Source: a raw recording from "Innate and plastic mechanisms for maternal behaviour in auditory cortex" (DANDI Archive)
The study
Mouse pups away from the nest emit ultrasonic distress calls, and virgin females can learn to retrieve them while co-housed with a mother and litter. The authors imaged calcium in excitatory or inhibitory neurons of female auditory cortex during pure tones, recorded pup calls and tempo-morphed calls, at several stages of co-housing, to ask how much call sensitivity is innate and how experience and oxytocin shape it.

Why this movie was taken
It is one of many recordings, not chosen for what it shows, and may be uneventful. A co-housed virgin female was imaged in vivo 24 h before her first retrieval, during pure tones in half-octave steps; sound times are not stored. Single grey panel: two-photon imaging of a calcium indicator (type not recorded) in inhibitory neurons; a cell brightens as calcium rises with firing. The clip is raw frames 213-446 of 1450, 0 to 59.14 s, 232 frames about 0.26 s apart. A 3-frame running mean (0.8 s) and slight smoothing blur fast changes. Fixed contrast, gamma 0.85, enlarged 1.5-fold; no motion or bleaching correction, so shifts of the whole picture may be movement. Scale not recorded; view may be rotated or mirrored.

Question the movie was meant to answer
Do inhibitory neurons change brightness while tones are played, which ones, and when?

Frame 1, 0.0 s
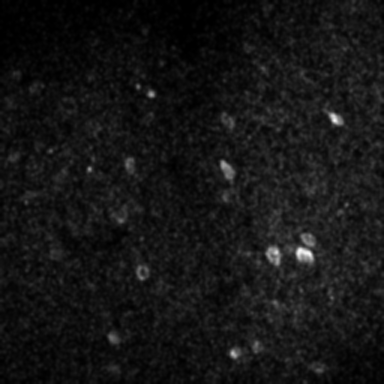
These are inhibitory neurons of the auditory cortex in a living female mouse, GABA-releasing cells scattered among unlabelled excitatory neurons. In auditory cortex generally, tones reach such cells from the thalamus and from neighbouring excitatory neurons; their spikes open calcium channels, and the GABA they release limits how strongly, how long and how selectively excitatory cells respond. The indicator reports that calcium, which typically rises quickly with a burst and decays more slowly. Half-octave tones probe which cells are driven, a baseline for asking how co-housing changes sensitivity to pup calls.

The labelled somata are sparse, as expected for a minority class. Several form rings around a dark centre, most clearly the isolated cell across the field from the bright trio, so the indicator fills the cytoplasm and is kept out of the nucleus, a common sign of healthy expression. Two members of the trio and a spindle-shaped cell far from it are brightest, while many others barely exceed the neuropil. Small bright spots are probably dendrites or the edges of somata crossing the plane.

One frame cannot separate firing from high resting calcium, strong expression or better focus, so brightness now is only each cell's starting point.

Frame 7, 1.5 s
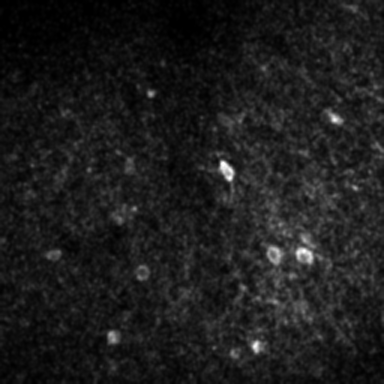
The inhibitory neurons do not change together. One of the two close neighbours at the edge of the field brightens first, between about 0.5 and 0.8 s, while its partner dims. A faint soma beyond the isolated ring-shaped cell becomes clear by 1.0 s. The elongated central cell stays steady until 1.3 s, then jumps by 1.5 s, when its process and many fine fibres in the neuropil around the trio also stand out. The trio's somata show no comparable rise.

The abrupt central rise, with process and neuropil joining in, fits a burst of spikes and shared synaptic drive, probably calcium entering dendrites and axons as well as the soma. A tone could provide that drive, but so could spontaneous activity or arousal.

Part of this is probably tissue movement in depth: several faint cells and small spots fade and the trio's outlines change, so the slower brightening and dimming elsewhere is weaker evidence of firing.

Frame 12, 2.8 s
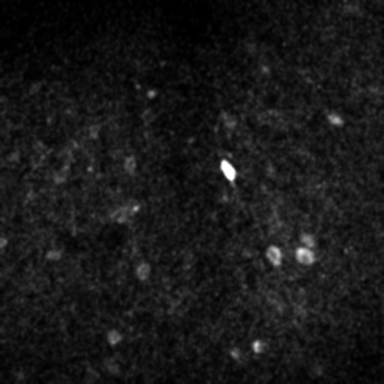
The central inhibitory neuron holds its high calcium while the other somata do not clearly join it. Its soma fills in completely by about 2.0 s, hiding the darker nucleus seen at 1.5 s. The saturated area is already shrinking by 2.8 s, so calcium has begun to clear after a peak near 2.0 to 2.3 s whose height is hidden. Probably the cell fired one strong burst, with calcium leaving the cell body slowly. Its processes leave from opposite ends, a bipolar shape common in VIP interneurons elsewhere, though shape alone cannot identify the type.

The neuropil roughly doubles on both sides of the field at 1.8 to 2.3 s and falls back by 2.8 s, while the nearly signal-free strip at the edge of the field stays dark. A gain this broad, confined to labelled tissue, fits calcium entering many fine fibres together, as shared synaptic drive would cause. The isolated ring cell and the edge pair blur or dim over the same moments and then partly return, so the tissue probably also shifts in depth and changes which fibres are in view. The trio's dimmest soma rises a little with the surrounding fibres; its two neighbours show no clear response.

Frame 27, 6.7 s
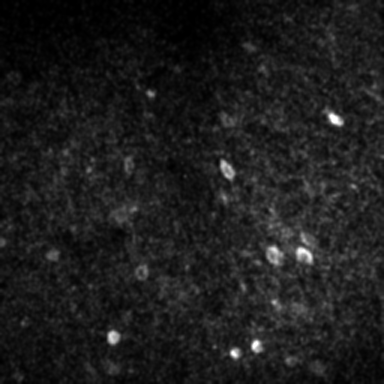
Activity passes from the central inhibitory neuron to a different few cells. The central cell's calcium is already falling at 3.6 s and drops quickly until about 4.1 s, then more slowly. Its darker nucleus is distinct again by 5.4 s. This decline over a second or two fits pumps and buffers clearing calcium after firing stops, and supports a burst rather than continued firing.

Between 4.6 and 5.4 s, two round somata rise together: the formerly dimmer member of the edge pair and another cell farther along that edge. Both stay bright to 6.7 s. The spindle-shaped cell near the side of the field climbs later, mainly from 6.1 to 6.7 s. The trio and the isolated ring cell stay nearly steady while the pair rises, so movement alone is an unlikely explanation.

The paired rise suggests shared input, perhaps a tone both cells prefer, and the later cell a separate drive. Spontaneous activity or arousal could equally explain them. At 6.4 to 6.7 s the neuropil brightens by about 40%, and the central cell and the trio's dimmest soma begin to edge up with it. This starts about five seconds after the first such rise and may be a second round of shared drive.

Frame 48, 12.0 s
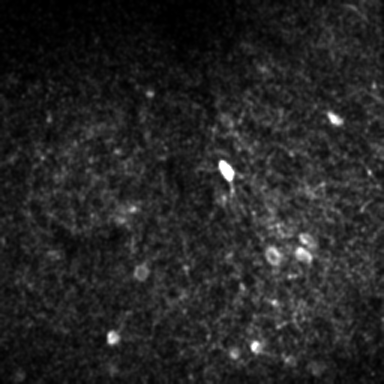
The central inhibitory neuron fires two more bursts on a nearly even schedule. Its calcium starts up at about 6.7 s, saturates the soma by 7.2 s, peaks near 7.4 s and has fallen sharply by 8.4 s, with the nucleus distinct again from 9.2 to 11.3 s. It climbs again from about 11.7 s and is saturated at 12.0 s. With the first burst near 1.5 s, the onsets lie about 5.1 s apart, which is what a regularly repeated sound would produce and is harder to explain by arousal or spontaneous firing.

The neuropil joins both times, rising by more than half near 7.2 s and about doubling at 12.0 s, with fine fibres standing out as around the first burst. This favours widespread drive arriving with the central cell's bursts. Several faint somata blur at 12.0 s, so the tissue probably also shifts in depth; a flinch to the sound could cause that.

The spindle-shaped cell peaks near 6.9 s, dips, and rises again from 8.4 to 9.5 s, off this schedule. The edge cell nearer the trio climbs gradually to about 10 s, while its partner has faded by 7.7 s and later partly recovers. The trio's two brightest cells barely respond; their dimmest neighbour and the isolated ring cell brighten at 12.0 s, partly with the fibres around them.

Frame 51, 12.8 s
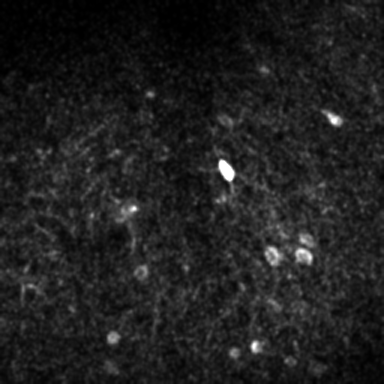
The central inhibitory neuron keeps its high calcium through this interval, so its third burst is either continuing or only starting to clear. The soma stays saturated, which hides any early fall, while its lower process dims by 12.8 s, as a thin process would if firing had eased or if it slipped out of focus.

The neuropil stays near double its earlier level until about 12.3 s, then falls to roughly a third above it by 12.8 s, on both sides of the field. The fall is much faster than the soma's, and fits thin fibres clearing calcium after shared drive stops. The tissue is probably moving back in depth as well: fibres around the trio fade as different ones appear, including a hooked process near the side and one below the bright cluster above the isolated ring cell. The spindle-shaped cell gains a visible process, and one trio soma shows its dark nucleus more clearly. This swap means single fibres cannot be followed, but it does not by itself explain a rise and fall of the whole neuropil.

The round soma farther along the edge from the close pair dims, mostly by 12.5 s, but keeps its outline. Calcium clearance could explain this, though the shift may exaggerate its speed. The trio's two brightest cells again show no clear response.

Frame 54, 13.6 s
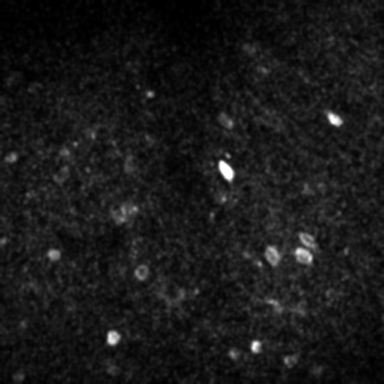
The central inhibitory neuron is starting to clear calcium from its third burst while the tissue settles back in depth. Its soma is still saturated at 13.6 s, but the saturated area has shrunk by about a third since 12.8 s. It has held saturation for about 1.5 s, longer than after the burst that peaked near 7.4 s, suggesting a longer or stronger discharge.

Much of the remaining change is probably in which cells lie in the imaging plane. From 13.1 s the hooked process and the fibre below the bright cluster fade, while the faint soma beyond the isolated ring cell returns along with others near the side of the field. The ring cell and the dimmest trio member show their dark nuclei more sharply. Fibres vanishing as somata emerge fits movement, although the neuropil's calcium is also still settling after its rise near 12.0 s.

The round soma farther along the edge from the close pair brightens again by 13.3 to 13.6 s with those returning cells, so its earlier dimming was probably mostly movement, not calcium clearance. The trio shows no clear response.

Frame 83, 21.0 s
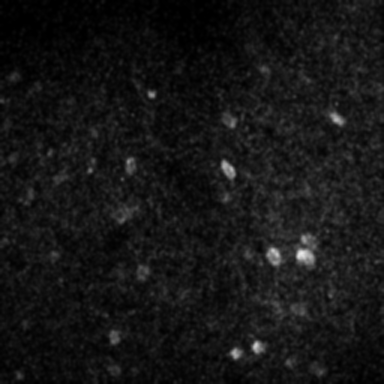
The central inhibitory neuron ends its third burst and then misses the next beat of the schedule. Its soma has dropped out of saturation and shows its nucleus again by 14.8 s, then dims more slowly to about 16 s, the same fast-then-slow fall as before. It rises only slightly at 17 s, and gives a small rise at 19.2 to 19.7 s, off the schedule, that has gone by 20.5 s.

At 16.9 to 17.7 s, about 5.1 s after the rise at 12.0 s, the neuropil near the trio brightens by about half and all three trio somata gain signal with it. Shared drive would do this, and a tone the central cell does not prefer could supply it. Part of the somatic gain comes from the brighter surroundings. The rise fades only after 19.7 s.

The spindle-shaped cell loses brightness from 13.6 s until about 19.7 s, so firing may have tapered. The dimmer member of the edge pair climbs by 18.4 s, holds to about 20.2 s and has partly faded at 21.0 s, a plausible calcium response. The round soma farther along that edge fades by 17.4 s, returns at 18.4 s and fades again by 21.0 s. A ring-shaped soma above the bright cluster does roughly the opposite, which favours depth shifts over shared input for those two.

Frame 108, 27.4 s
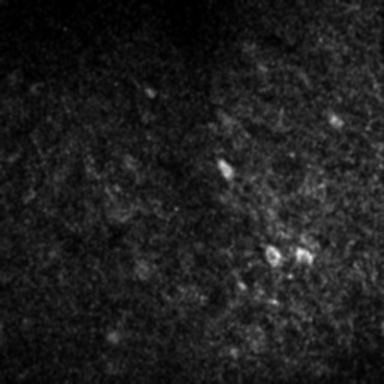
The inhibitory neurons stay mostly quiet, with a small shared rise near 22.5 s and a larger one from about 26.6 s. In the quiet stretches the central neuron holds moderate calcium with its nucleus visible. At 22.0 to 22.8 s the neuropil near the trio gains about a quarter, and the trio's two brightest cells, the spindle-shaped cell and the edge pair brighten briefly together. Sharpness changes too, so this is a weak response at best.

By 27.4 s the neuropil has brightened much more, most strongly around the trio, where small bright spots appear, probably dendrites or axon segments. The central soma brightens and fills in, consistent with renewed firing, though short of saturation. The edge pair has nearly vanished and the isolated ring cell blurs, so the tissue has again shifted in depth; those losses do not show inhibition. The trio's two brightest somata gain little beyond their surroundings.

Both rises fall where the earlier ones predict, about 5.1 s apart: 1.5, 6.7, 11.8, 16.9, 22.0 and 27.1 s. Such even timing points to an outside drive, most simply the tones, with the response varying from one presentation to the next. Movement or arousal alone would not be expected to keep this beat, although a sound could also make the animal flinch.

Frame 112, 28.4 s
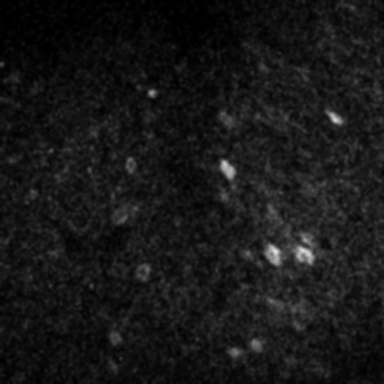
The widespread rise ends as the tissue probably returns to its earlier depth, and little new firing is evident. Around the trio, fibres and small bright spots fade between 27.6 and 28.2 s, when neuropil brightness drops most of the way back. Over the same moments, the isolated ring cell, the ring-shaped soma above the bright cluster and the edge pair regain outlines, and the spindle-shaped cell sharpens. Such an exchange of fibres for somata shows that movement contributes. It does not make the neuropil rise at 27.4 s a focus effect alone, because that rise came on the same five-second beat as the earlier ones; real calcium clearing from thin fibres within a second is the likelier main cause.

The central inhibitory neuron peaks at about 27.6 to 27.9 s and starts to dim by 28.4 s, a modest response after which calcium clears. Its nucleus shows faintly at 27.6 to 27.9 s and the soma looks more even at 28.4 s, which suggests a slightly different slice through the cell. The trio's two brightest somata hold nearly steady, again without a clear response.

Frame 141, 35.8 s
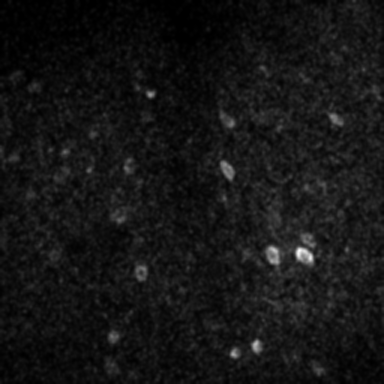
One member of the edge pair, the one nearer the trio, gives the clearest new responses while the central inhibitory neuron quiets. The edge cell rises in three waves, peaking near 29.4, 31.7 and 34.6 s with dips at 30.2 and 32.8 s, then falls by 35.8 s. Its partner and the round soma farther along that edge also brighten by 29.7 to 30.2 s, so refocusing probably contributes to the first wave. The partner stays low during the two larger waves and hardly changes in the final fall, which favours repeated firing in one cell followed by calcium clearance.

The central neuron fades mainly by 30.2 s, then holds moderate calcium with its nucleus visible. This supports renewed firing around 27.4 s. The spindle-shaped cell peaks at about 29.4 to 31.0 s and declines to about 33.8 s, probably its own calcium transient, though its softer outline leaves room for movement.

The trio's somata remain nearly steady, and the neuropil stays flat at about 32.3 s, when the five-second schedule would bring the next rise. A tone this patch does not prefer would explain that gap. The edge and spindle cells rise away from that schedule, so spontaneous activity or their own inputs are likelier causes for them.

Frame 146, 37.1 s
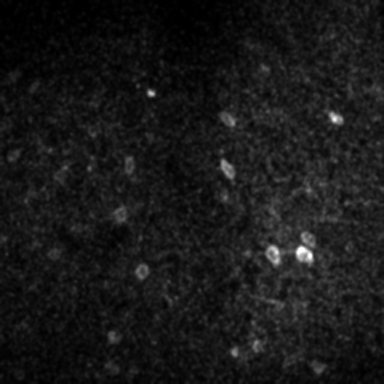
The spindle-shaped inhibitory neuron near the side of the field gives the clearest possible new response. Its soma stays moderate until 36.6 s, then brightens by 37.1 s. An onset this quick fits calcium entering with a spike burst, but only its first moments are visible, and the tissue is shifting in depth.

That shift shows in the trio's dimmest member and the isolated ring cell, whose outlines open into clearer rings, while fibres emerge near the trio, including one between its two brightest somata. The edge cell nearer the trio keeps fading to 37.1 s, but its partner now fades too, so focus probably adds to calcium clearance.

The neuropil around the trio brightens mainly at 37.1 s, yet the central neuron keeps moderate calcium and a visible nucleus. At 1.5, 12.0 and 27.4 s it was bright as fibres appeared, so its bursts and the fibre-rich view can separate. The trio again shows no clear response.

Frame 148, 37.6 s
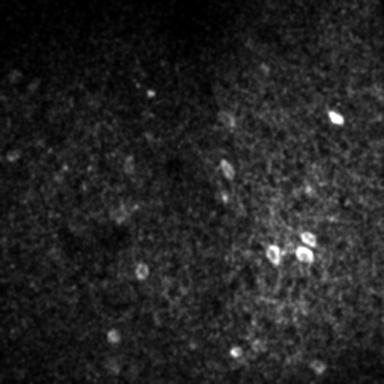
Several inhibitory neurons respond together, including the trio's first strong response, while the spindle-shaped neuron's burst continues. The spindle cell climbs through 37.4 s and saturates by 37.6 s, supporting the burst suggested by its earlier onset. Over the same half second the trio's dimmest soma more than doubles, mostly after 37.4 s. Its two neighbours gain a smaller amount in their cytoplasm, their nuclei still dark. The isolated ring cell, the edge cell farther from the trio and the round soma along that edge brighten as well.

The neuropil about doubles, most around the trio, which fits shared synaptic drive reaching somata and fibres together. It comes two beats of about 5.1 s after the rise near 27 s, the beat between having been silent. A tone is therefore the simplest source, and its strength could mean this patch prefers that tone.

Tissue movement still contributes: faint somata on the far side blur, and the edge cell nearer the trio stays faint as its partner brightens. But similar views at 1.5 and 27.4 s came without such a strong trio rise, so movement alone is unlikely here. The central neuron does not visibly respond, so the cells recruited differ from one beat to the next.

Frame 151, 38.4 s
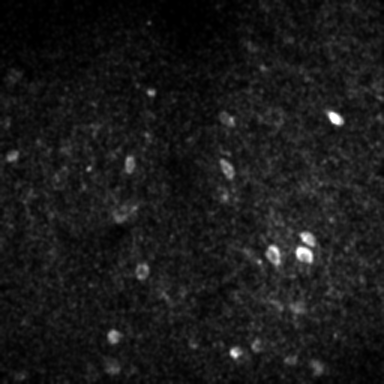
The spindle-shaped inhibitory neuron keeps its high calcium while the neuropil around the trio quiets. Its soma peaks at 37.9 to 38.1 s and its saturated area is shrinking by 38.4 s, so clearance has probably begun. Holding this level as the tissue shifts strengthens the case for a real burst.

The trio's dimmest soma peaks at 37.9 s, at about three times its earlier brightness, stays bright at 38.1 s, then dims by 38.4 s. Its neighbour across the gap also loses some brightness, while the one beside it barely changes. The isolated ring cell rises and falls over the same moments. The neuropil is already fading by 38.1 s, so soma and fibres do not fall together; thin processes clearing calcium sooner than cell bodies would explain this.

Movement in depth also contributes. Faint far-side somata and those along the edge sharpen as the fibres fade, and a bright spot between the trio's somata gives way to one beyond them. Movement does not readily explain a threefold rise in one soma beside smaller ones, so the shared drive proposed at 37.6 s still fits best. The central neuron keeps moderate calcium, without a burst.

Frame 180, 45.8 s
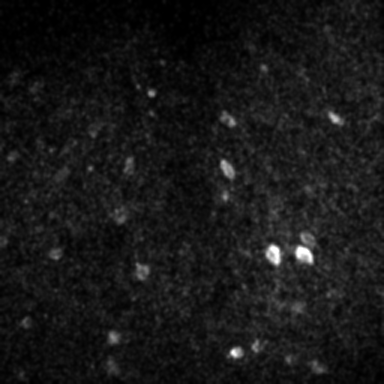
The trio's two brightest inhibitory neurons now give their clearest response, within a rise shared by many cells. From about 41.3 s both brighten sharply, the one across the gap doubling by 43.0 s. Its calcium then falls by about a quarter to 45.1 s and climbs again by 45.8 s, while the other stays raised, suggesting repeated or sustained firing. The edge cell farther from the trio more than doubles by 42.2 s and stays high. The round soma along that edge rises about fourfold by 43.5 s and has faded by 45.6 s. The trio's dimmest soma and the isolated ring cell gain smaller amounts.

Somata across the field had softened and dimmed by 41.0 s, so refocusing exaggerates this onset. The rise also begins nearly a second before the next five-second beat, so a tone alone probably did not start it. The central neuron brightens from about 42.2 to 43.3 s, closer to that beat, with a process visible, a modest response.

Two earlier transients end first. The spindle-shaped cell leaves saturation by 40.2 s, falls further by 41.0 s, then partly rebrightens at 42.0 and 43.8 s. The trio's dimmest soma is back near its earlier level by 39.7 s, which makes its rise at 37.6 s more convincing as a real transient.

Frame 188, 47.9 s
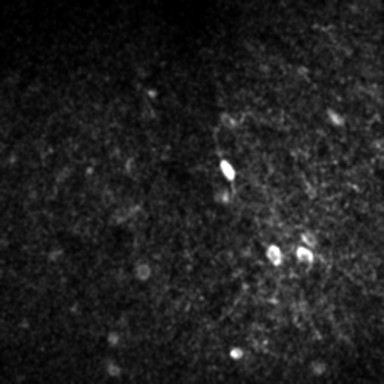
The central inhibitory neuron fires another strong burst after a quiet second. Its calcium stays moderate, with the nucleus visible, to 47.1 s; by 47.6 s its cytoplasm and both opposite processes brighten, and by 47.9 s the soma saturates. The upper process, now seen arching past the neighbouring soma, probably carries calcium too, as happens when spikes spread into dendrites.

The neuropil brightens by about three quarters over the same moments, mostly around the trio and toward the nearby side. The tissue also shifts in depth: the isolated ring cell softens and the edge cell nearer the trio nearly disappears. This combination resembles 1.5, 6.9, 12.0 and 27.4 s, and it again falls on the beat of about 5.1 s, nine intervals after the first. That timing makes a tone the best explanation for the burst and the neuropil rise, with new fibres in the plane adding to the second. Arousal could still change how strongly the cell answers.

The trio's two brightest somata lose a little brightness by 46.6 to 47.1 s, then gain no more than the fibres around them, so they do not visibly join the burst. Their dimmest neighbour begins to brighten at 47.9 s.

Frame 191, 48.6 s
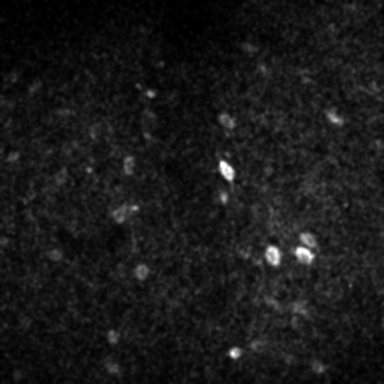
The central inhibitory neuron's burst is already ending, with calcium starting to clear from the cell body. The soma stays saturated through 48.4 s, then its nucleus begins to show by 48.6 s. Calcium is still high, but saturation lasted well under the 1.5 s or more of the third burst, which suggests a shorter discharge here.

The cell's arching upper process fades by 48.4 s while the lower one weakens but remains, as faster clearance from thin processes would produce. The tissue is also returning in depth: fibres around the trio disappear mainly between 48.1 and 48.4 s, as the soma above the central cell and several faint cells beyond the isolated ring cell gain clear outlines. This exchange exaggerates the fall of the neuropil, but the rise at 47.9 s kept to the regular beat, so some of it was probably real calcium now clearing.

The trio's two brightest somata stay bright with nuclei visible and show no clear response. Their dimmest neighbour peaks at 48.1 to 48.4 s and eases by 48.6 s, a small transient following the central cell's.

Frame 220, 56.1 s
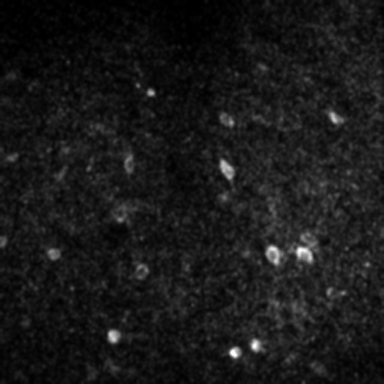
The edge cell nearer the trio fires the clearest new transient, after the central inhibitory neuron clears calcium from its burst. The edge cell shows a faint ring at 51.2 s, then jumps between 53.8 and 54.8 s, holds to 55.6 s and begins to ease by 56.1 s. Its close partner does not rise with it and the neuropil is quiet at that moment, so a burst in this one cell is more likely than refocusing. The same cell responded between 29.4 and 34.6 s. Its rises do not follow the five-second beat, so spontaneous firing or other input is likelier than tones.

The central neuron falls mainly by 49.4 s, supporting a short discharge at 47.9 s. It rises a little at 50 s, off the beat, and again at 52.7 to 53.2 s. That second rise comes on the beat, with a neuropil gain of up to about half across the field and a brighter dimmest trio soma, so it is probably a weak response to the next tone.

The spindle-shaped cell brightens modestly at 49.9 to 51.2 s and fades by 53.5 s, possibly a small transient. The round soma farther along the edge brightens near 50.4 s and again at 56.1 s, but so does the faint soma beyond the isolated ring cell, so movement probably contributes. The trio's two brightest somata lose brightness, perhaps the tail of their earlier response.

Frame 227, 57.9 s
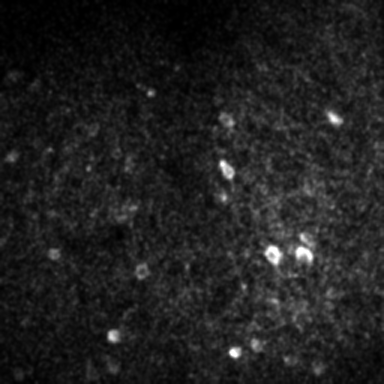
The trio's two brightest inhibitory neurons gain calcium first, from about 56.3 s, and the neuropil around them follows, mainly by 57.9 s. The two bright somata gain cytoplasmic signal while their nuclei stay dark, the one across the gap most, and more than the fibres around them. The dimmest brightens along one edge by 57.9 s, when fibres emerge beneath the group. The neuropil rise falls on the five-second beat and resembles 37.6 s, so a tone is its likely source. The trio's start more than a second before that beat needs another drive, such as spontaneous activity or arousal.

Movement in depth also contributes: the soma above the isolated ring cell's cluster fades as faint cells near the edge pair appear.

The edge cell nearer the trio has fallen since 56.1 s while its partner stays bright, supporting a burst that has ended, though focus may speed the decline. The spindle-shaped cell brightens from about 56.3 s, possibly a new transient. The central neuron brightens at its upper end at 57.9 s, but its nucleus remains visible, so a burst is not yet clear.

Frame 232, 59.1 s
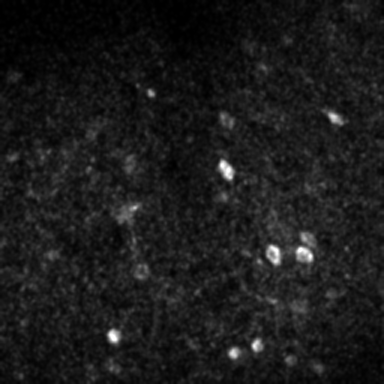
The central inhibitory neuron completes the burst hinted at 57.9 s. Calcium spreads from its bright upper end to fill and saturate the soma by 58.4 s, and its lower process stands out. The soma holds that level at 58.6 s, then its nucleus begins to show by 58.9 to 59.1 s, so clearance has probably started after a discharge about as short as that at 47.9 s.

The neuropil peaks near 58.1 to 58.4 s and is quiet by 59.1 s, while the trio's two brightest somata lose a little signal. This burst and neuropil rise come eleven intervals of about 5.1 s after the first pair near 1.5 s, so the drive is most simply a repeated tone that has just ended. The tissue again moves in depth: the round edge soma dims as its process appears, then recovers as fibres fade. The edge cell nearer the trio also rebrightens, so focus may explain part of its earlier decline. The spindle-shaped cell dims by 58.4 s, leaving its suspected transient uncertain. For these off-beat cells, spontaneous activity and movement remain hard to separate.

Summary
Inhibitory neurons in auditory cortex release GABA onto their neighbours, limiting how strongly, how long and how selectively those cells respond. Each burst of spikes lets in calcium, which pumps and buffers then clear over a second or two.

In this minute the neuropil brightened on a regular beat of about 5.1 s, at 11 of 12 expected moments starting near 1.5 s, missing only the one near 32.3 s. The central bipolar neuron kept the same beat but answered selectively: strongly from about 1.5, 6.7, 11.8, 47.6 and 57.9 s, moderately near 27.1 s, and weakly or not at all on the others. At 37.4 s the trio's dimmest soma, the spindle-shaped cell, the isolated ring cell and others rose together without it. The edge cell nearer the trio rose at 29 to 35 s and 54 to 56 s, off the beat. The trio's two brightest cells were most raised from 41.3 to 45.8 s, starting before the beat. Shifts of the tissue in depth changed which fibres and faint somata were in view.

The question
Largely yes. Sound times are not stored, but the even 5.1 s timing makes tones the likely drive of the recurring rises. Another tone recording from this mouse, and one of excitatory cells in another mouse, show the same interval at the same place in the frame count; this mouse's tempo-morphed call recording does not show it clearly. The central neuron is the most convincing tone-driven cell. The trio's dimmest soma follows the beat more weakly and the isolated ring cell weaker still. The spindle-shaped cell and the trio's two brightest cells joined the 37.4 s response but otherwise changed largely off the beat, as did the edge cell nearer the trio, so spontaneous activity, arousal or movement may drive them. Which tone came when cannot be read. A sound-triggered flinch could add movement on the same beat.

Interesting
1. The central neuron answers some beats strongly (1.5, 6.7, 11.8, 47.6 and 57.9 s) and others barely (16.9, 22.0, 32.3 and 37.4 s), as a frequency-tuned cell would. High confidence in the timing, moderate in tuning. Test by aligning the full recording to the tone list.

2. The neuropil responds on nearly every beat, even when few somata do. In visual cortex, neuropil responses are also more reliable than those of nearby somata [PMC5519560]. Moderate to high confidence in a real signal, because depth shifts contribute. Test with a calcium-insensitive reference marker and pupil and face tracking.

3. The central neuron's discharge varies in length: it stayed saturated to about 14 s in the third burst, but for under a second from 47.9 and 58.4 s. Longer firing could give its targets more prolonged inhibition. Moderate confidence, since saturation hides the peaks. Test with unsaturated faster imaging plus cell-attached spike recording.

